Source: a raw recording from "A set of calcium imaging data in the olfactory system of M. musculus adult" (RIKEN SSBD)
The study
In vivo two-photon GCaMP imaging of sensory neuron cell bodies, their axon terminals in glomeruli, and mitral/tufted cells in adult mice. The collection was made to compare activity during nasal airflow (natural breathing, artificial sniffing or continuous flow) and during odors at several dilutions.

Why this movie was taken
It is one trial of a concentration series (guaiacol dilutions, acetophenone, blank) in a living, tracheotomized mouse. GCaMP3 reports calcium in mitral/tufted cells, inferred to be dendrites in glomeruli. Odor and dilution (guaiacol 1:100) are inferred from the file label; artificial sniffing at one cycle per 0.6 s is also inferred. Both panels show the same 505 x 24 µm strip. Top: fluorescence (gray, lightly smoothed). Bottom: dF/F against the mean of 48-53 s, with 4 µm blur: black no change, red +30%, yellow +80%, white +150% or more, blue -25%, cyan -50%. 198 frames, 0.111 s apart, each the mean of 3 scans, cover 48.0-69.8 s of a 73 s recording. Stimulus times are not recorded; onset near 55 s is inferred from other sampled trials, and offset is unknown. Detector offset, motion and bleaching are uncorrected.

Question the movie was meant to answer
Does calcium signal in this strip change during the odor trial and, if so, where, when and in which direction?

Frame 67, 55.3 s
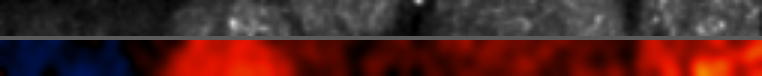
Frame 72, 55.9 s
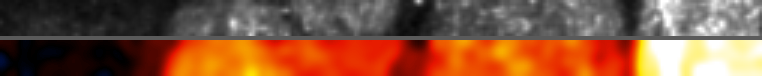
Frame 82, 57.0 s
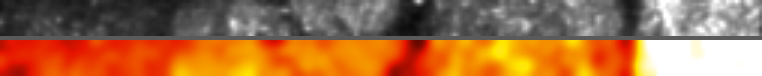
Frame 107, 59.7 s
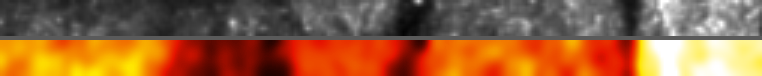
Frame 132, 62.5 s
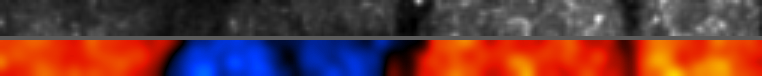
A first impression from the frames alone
Two neighbouring tuft groups exchange activity: the far end climbs while the patch next to it fades. Seen: at 55.3-55.4 s the farther patch is excited while the far end is slightly but coherently below rest. The far end is near rest at 55.9-56.1 s and rises from 56.6 s. At 58.0 s the two are similar, and from 58.5 to 61.1 s the far end is high while the farther patch falls through rest. Inference: two independent time courses (slow recruitment and fast adaptation) could coincide. Alternatively, the early responder could inhibit its neighbour through periglomerular or short-axon cells, releasing it as it fades. The early dip is small, and the far end is already slightly low at 54.8 s, so evidence for initial inhibition is weak.

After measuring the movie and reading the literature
Neighbouring smell-bulb patches trade activity; cause undecided
In one strong-guaiacol trial, a patch of olfactory-bulb output-cell dendrites builds up slowly while the patch beside it fades from an early peak; separate time courses are the simplest explanation, but release from inhibition is not excluded because the calcium signal is too slow to settle which change begins first.

The available tests do not decide the cause: one trial per condition, one mouse, no sensory-input imaging, and an order-of-events test that depends on calcium decay. What is seen is clear. In the single strong-guaiacol trial, the neighbouring patch jumps to about +0.56, holds for about two sniffs and fades through rest by 60.6 s, while the far end does almost nothing for a second and then climbs to +0.74, crossing at about 57.6 s. Every column within each patch follows its patch.

Processing is an unlikely source. Each frame averages three scans over 0.11 s, far shorter than the exchange; the 4 um blur is small against the roughly 60-90 um patches; whole-cycle bins, crests and troughs agree; motion is at most 0.15 pixel and the blank moves little. The strip samples only part of each patch, so the neighbours outside it are unknown. Colour scaling and the detector offset affect sizes, not signs.

Does the fading patch release the other? In fluorescence the far end leads by 0.9-1.2 s at every level. But calcium outlasts activity. Corrected with a 0.2 s decay the lead persists; at 0.4 s the first 10% is a tie; at 0.6 s or more the neighbour starts to weaken first. Its fall at odour end suggests 0.3-0.45 s. So release as the initial trigger is not excluded, although later stages favour the far end leading.

The slow exchange appears in 0 of 4 other movies. In 2 of 2 weaker guaiacol trials the neighbour stays active, the far end stays near rest, and they swap signs at odour end. With acetophenone the far end recruits slowly while its neighbour is already suppressed. Of ten patch pairs, only this one is always opposite when both exceed 0.1: 5 of 5 epochs, a small, post hoc count. Against a general trade, their slow trends are positively correlated at both low doses, and sniff-to-sniff coupling is inconsistent.

I favour two territories of different sensitivity, one adapting and one recruiting slowly (57%). Antagonism, direct or shared, remains open. The initial dip is partly a flow effect.

The nearest opened paper describes that combination for glutamate input in one field: the most sensitive glomerulus adapts at high dose while others facilitate (PMC8059884). Circuit feedback contributes modestly to adaptation (PMC8578712). What remains new is this border-sharing pair's sign opposition and offset swap. The source paper could not be read. A new case of a known kind, with a modest lead on antagonism.

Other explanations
1. N inhibits F and releases it as N weakens (periglomerular or short-axon cells), as main or major contributor: about 18%. For: 2 of 2 low-dose trials (F silent while N is active; offset swap 61.58/61.60 and 61.62/61.75 s); acetophenone order; N leads early at tau 0.6 s or more. Against: F reaches 43% of maximum before N's fluorescence has lost 10%, and F leads at tau 0.2 s; F creeps up at low dose while N also rises (slopes +0.017/+0.019 and +0.026/+0.041 per s); odour end changes all patches; the initial dip is partly shared with the blank.

2. F suppresses N: about 7%. For: fluorescence order at 1:100. Against: in acetophenone N is half-suppressed at 55.04 s, before F's half-rise at 56.50 s.

3. Shared inhibition or drive from other glomeruli (right-hand patch, M): about 16%. For: N and M both undershoot after guaiacol while F, C and the right-hand patch stay high. Untested.

4. Artefact: about 2% for the exchange; flow contribution to the initial dip is likely. Shifts at most 0.15 px, sharp border, blank changes only to about -0.09.

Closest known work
Nearest opened: PMC8059884 (passages). Glutamate imaging on M/T dendrites: with rising concentration strong glomeruli adapt more and weak ones gain slowly increasing responses; the Fig. 5E caption describes the most sensitive of four glomeruli in one field adapting while others facilitate. Same: dose-dependent adapting and facilitating glomeruli in one field. Left as new: calcium in one border-sharing pair, its opposite signs (5 of 5 qualifying epochs) and the offset swap at low dose (2 of 2), not seen in the passages read.

PMC8578712 (opened, passages): blocking multisynaptic pathways reduces adaptation; M/T suppression survives GABA-B block.

PMC11908152 (opened, passages): M/T glomeruli that rise then fall, or are suppressed then excited, with dose; its model attributes the rise-then-fall type to interglomerular inhibition. It says the fall with dose is not rapid adaptation. Differs: amplitude across dose, not an exchange within a trial.

PMC3578271 (opened, passages): OFF responses in juxtaglomerular neurons; different cells.

PMC7335155: abstract only. PMC6666444, PMC4633092, PMC3761593: not in the open collection.

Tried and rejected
- My first version said the order of events rules out release. Decay correction does not support that: the start is a tie at tau 0.4 s and reverses at 0.6 s or more. Withdrawn.
- F-suppresses-N as a fixed rule: contradicted in 1 of 1 acetophenone trials.
- Sniff-by-sniff trade: r -0.19 (1:100), -0.16 and -0.58 (low doses), +0.05 (acetophenone), +0.52 (blank), 10 cycles each; no consistent support.
- Slow-trend correlation F-N: -0.81 at 1:100 but +0.68 and +0.67 at low doses, so the trade is not general.
- Initial dip as inhibition by N: not established.
- Offset synchrony as proof of coupling: other patches change then too. C-patch offset times are unreliable because its levels before and after are nearly equal.
- Sniff phase was computed and is not interpretable here.

